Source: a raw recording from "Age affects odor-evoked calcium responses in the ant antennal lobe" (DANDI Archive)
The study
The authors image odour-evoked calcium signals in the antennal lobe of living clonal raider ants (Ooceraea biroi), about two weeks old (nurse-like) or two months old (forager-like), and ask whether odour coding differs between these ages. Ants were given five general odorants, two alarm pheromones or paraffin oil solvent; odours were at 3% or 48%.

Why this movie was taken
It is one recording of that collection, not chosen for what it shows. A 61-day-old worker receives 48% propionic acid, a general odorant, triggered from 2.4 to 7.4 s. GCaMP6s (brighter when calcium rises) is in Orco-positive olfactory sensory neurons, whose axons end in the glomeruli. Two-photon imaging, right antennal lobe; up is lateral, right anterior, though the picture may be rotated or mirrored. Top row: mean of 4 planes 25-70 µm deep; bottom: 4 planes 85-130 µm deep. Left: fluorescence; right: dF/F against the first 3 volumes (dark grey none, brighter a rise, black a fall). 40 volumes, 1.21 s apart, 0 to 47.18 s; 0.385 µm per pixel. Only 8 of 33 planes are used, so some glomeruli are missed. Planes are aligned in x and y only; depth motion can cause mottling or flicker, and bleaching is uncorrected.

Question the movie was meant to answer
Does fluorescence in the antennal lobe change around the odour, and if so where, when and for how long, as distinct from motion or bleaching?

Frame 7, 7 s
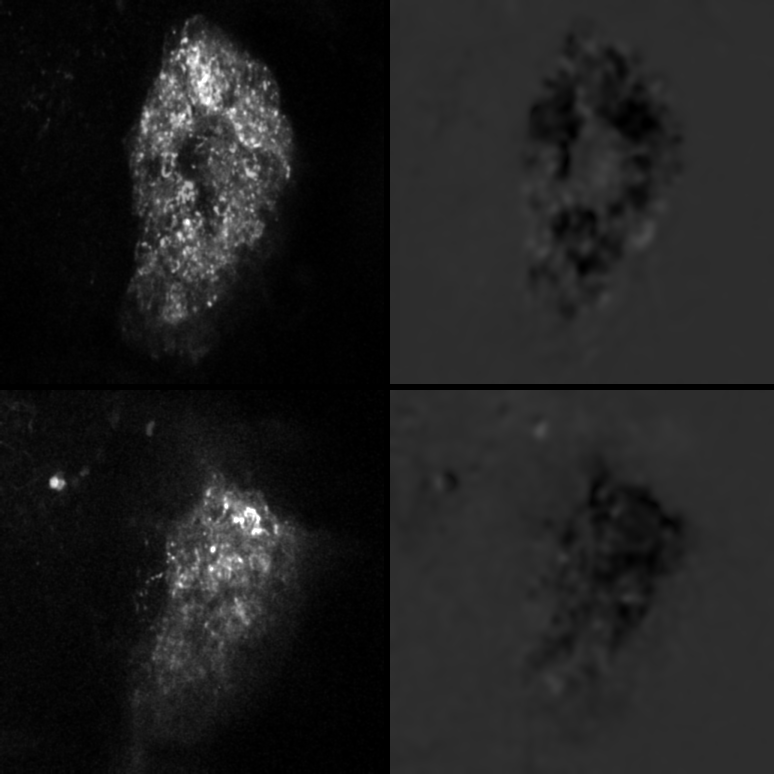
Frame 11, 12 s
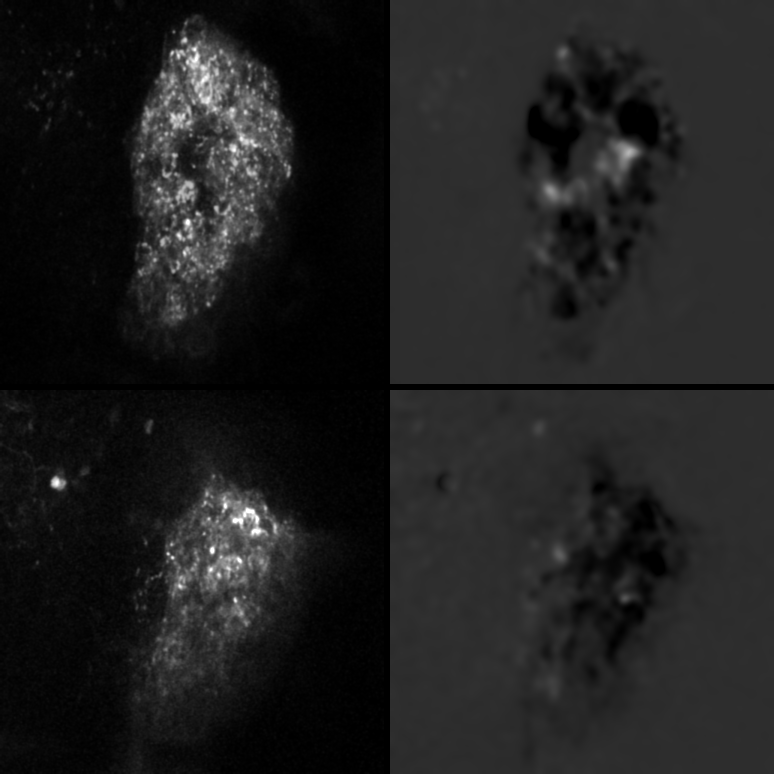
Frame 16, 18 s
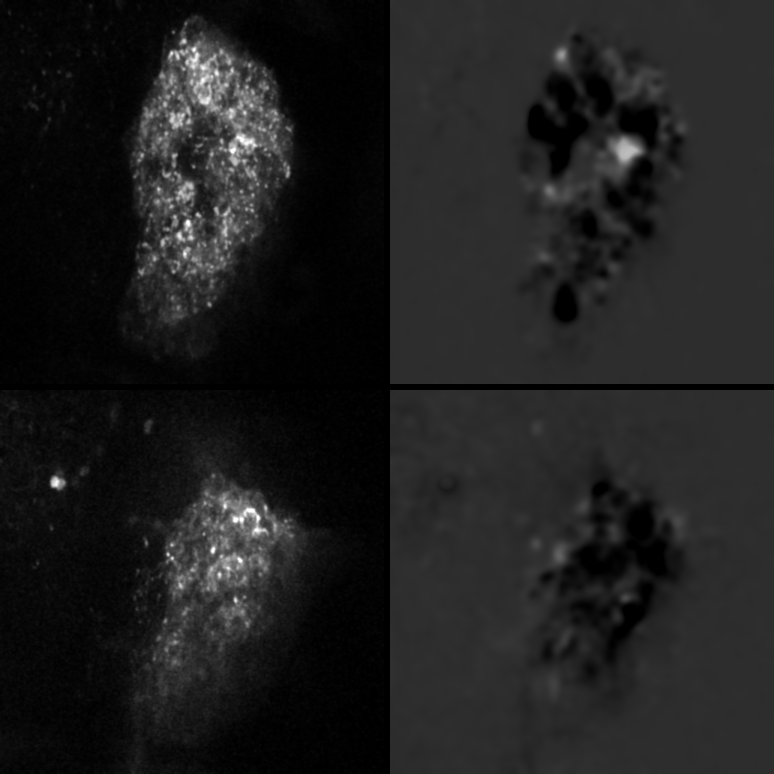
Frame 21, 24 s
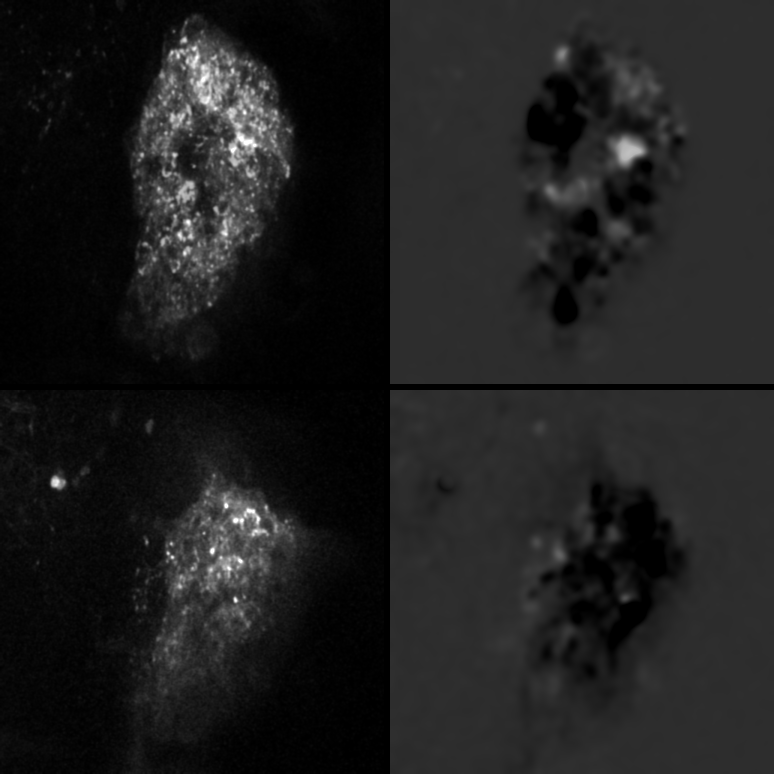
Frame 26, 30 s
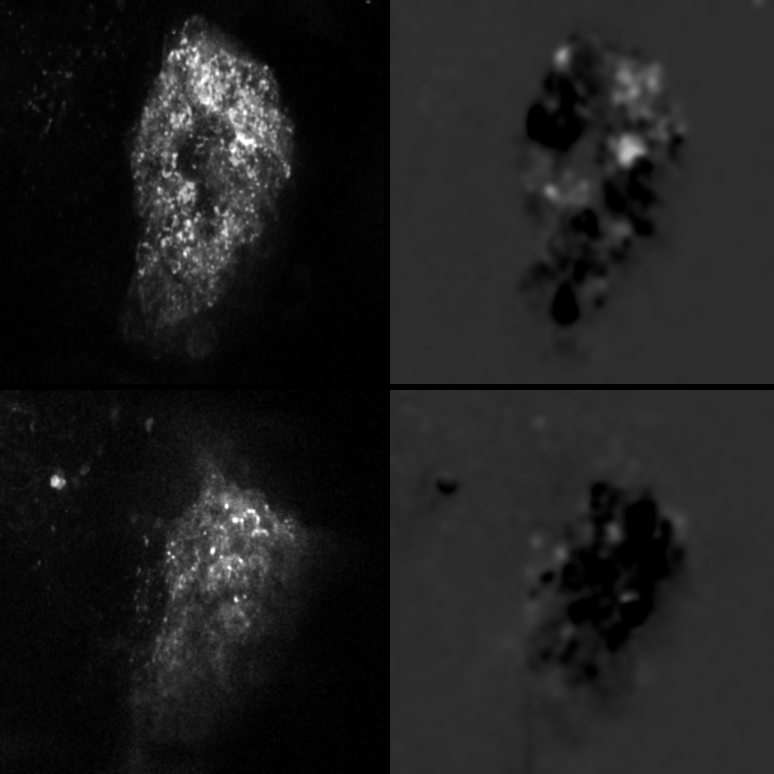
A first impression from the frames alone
A glomerulus-sized group of Orco terminals dims after the acid arrives, recovers over about 25 s and then overshoots. Seen: a compact patch darkens from 6 s, is deepest near 15 s, recovers by about 29 s and ends above baseline. The earlier notes record the same dip and recovery in a second acid trial but not in the alarm pheromone trial. Inference: the acid may silence spontaneously active sensory neurons, or local interneurons may inhibit their terminals, with a late rebound. The time course far outlasts the 5 s odour and the usual GCaMP6s decay. A movement provoked by the acid could also repeat, and the overshoot was weaker in the repeat.

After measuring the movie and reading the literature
Acid odour dims some ant smell-centre glomeruli
In one ant, the same glomerulus-sized spots of smell-neuron endings dimmed for tens of seconds in both trials with strong propionic acid and not in one trial with an alarm pheromone, which fits temporary quieting of normally active neurons, although a small shift in focus is not excluded for the spot first reported.

What cannot be done here comes first: the full stack, a solvent trial and a red reference are missing, so cause and mechanism stay untested.

The dimming is seen in 2 of 2 acid trials of one ant and in 0 of 1 pheromone trial. A patch about 12 um across leaves the control course at about 5-6 s and falls to a minimum at 14.5 s, by 31% with an ROI taken from the other trial and 42% with its own. It regains baseline near 29 s and ends about 20% above it. In the repeat, at the same lobe site although the field had moved by about 17 pixels, it falls 46% at 15.7 s. The two dip maps agree better than shifted pairs (0.49 against at most 0.33) and not at all with the pheromone map. Of 408 discs over the lobe, 29, 76 and 0 dimmed by over a quarter in main, repeat and pheromone.

It is one of several. A posterior patch falls 45-50% and the medial tip about 50%, both slower and incompletely recovered.

Averaging four planes 15 um apart could turn a depth shift into such a dip. I calibrated this: of 124 patches dimmed by motion in the two unstable ants, none kept a texture correlation of 0.90. The posterior patch did through about the first 17 s, with halved contrast, as a brightness change would. The anterior patch did not (0.71-0.89), and 8% of motion patches reach 0.70. Its best support is the steady ring in the repeat (0.91); in main the ring drifted too. Slow drift may also keep texture better than the abrupt motion I calibrated on.

A second acid ant shows a posterior-lateral patch falling about 30% in held-out frames, its ring only 3-6%. Yet carrying over the first ant's ROIs finds nothing special, so I claim no shared glomerulus. A third ant was unusable.

I infer a calcium fall in some Orco terminals of this ant: about 80% for the posterior patch, 65% for the anterior one. Receptor silencing and presynaptic inhibition cannot be told apart. The overshoot is doubtful as rebound: the patch began both acid trials dimmer, relative to the lobe, than in the pheromone trial and ended near or above that level.

The source reports a very small negative propionic acid deflection in two glomeruli of young ants. In flies the same acid lowers calcium in some receptor-axon glomeruli, sometimes with a positive off response. What is left as new is depth and slowness in an ant: a new case of a known kind.

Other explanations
1. Slow depth shift evoked by the acid: about 25% for the anterior patch, 10% for the posterior. For: planes are 15 um apart, the patch about 12 um; anterior texture changed; ring texture drifted in main. Against: same site from a differently placed field, posterior texture kept, repeat ring 0.91. In-plane shift was at most 1 px. A mixture of both is possible.
2. Bleaching alone, below 3%: the pheromone trial falls about 15-24% in the same ROIs without the deep fall and recovery.
3. Acid quenching of GCaMP in terminals, about 5-7%. Established knowledge: GCaMP is pH sensitive. Against: vapour reaches the antenna, and the effect is patchy with some spots rising. Not tested.
4. Solvent, air or touch, about 5%: 0 of 1 pheromone trial shows it with the same paraffin oil delivery (methods), but n is one and solvent alone was not seen.
5. Receptor or sensillum silencing versus lateral inhibition: open. Some spots rise in the same trial.
6. Overshoot as rebound versus recovery from a depressed start: the ratios allow a substantial share of the latter; trial order unknown.

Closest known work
Nearest: PMC5960692 (opened, passages): Drosophila receptor axons and projection neurons; acetic and propanoic acid induced negative responses in some glomeruli during the stimulus, sometimes followed by positive off responses. Same: acid, dip then rise. Differs: fly; dips described during the stimulus; no minimum 7 s after odour end or recovery over tens of seconds in the passages read. Left as new: depth, slowness and ant species only.
PMC11265976 (source, opened in part): small negative propionic acid deflection in G2/G3 of young ants, smaller with age. Same species, odour and sensor; differs in size, age and perhaps glomerulus.
PMC5676773 (opened, passages): odours inhibit basal firing of Drosophila receptor neurons, confirmed as glomerular GCaMP6m changes; linalool lowers Or56a calcium. Other odours.
PMC6957311 (opened, passages): chloride imaging; acetic acid raises chloride at the antennal tip without significant calcium response. Other sensor and site.
PMC2841603 (opened, passages): Camponotus projection neurons, 12% of responses are calcium decreases, slower than excitation. Postsynaptic cells, seconds long.
PMC13733831 (opened, no relevant text).

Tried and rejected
Bleaching as cause. In-plane drift, at most 1 px. Chance overlap of maps, shifted r at most 0.33. Motion as source of the posterior dip: 0 of 124 motion-made patches keep texture 0.90. Claim that a second ant shows the same glomerulus: dropped, since fixed ROIs for all three patches gave 0.00, -0.10 and -0.16 against lobe -0.08; the anterior area at guessed sites was about flat or up at 12-21 s and down 0.2-0.3 late. Third ant discarded for motion. Deep planes at the same xy show no compensating rise, but are too far away to settle a small shift. Searches on GCaMP quenching and acid suppression found nothing closer.

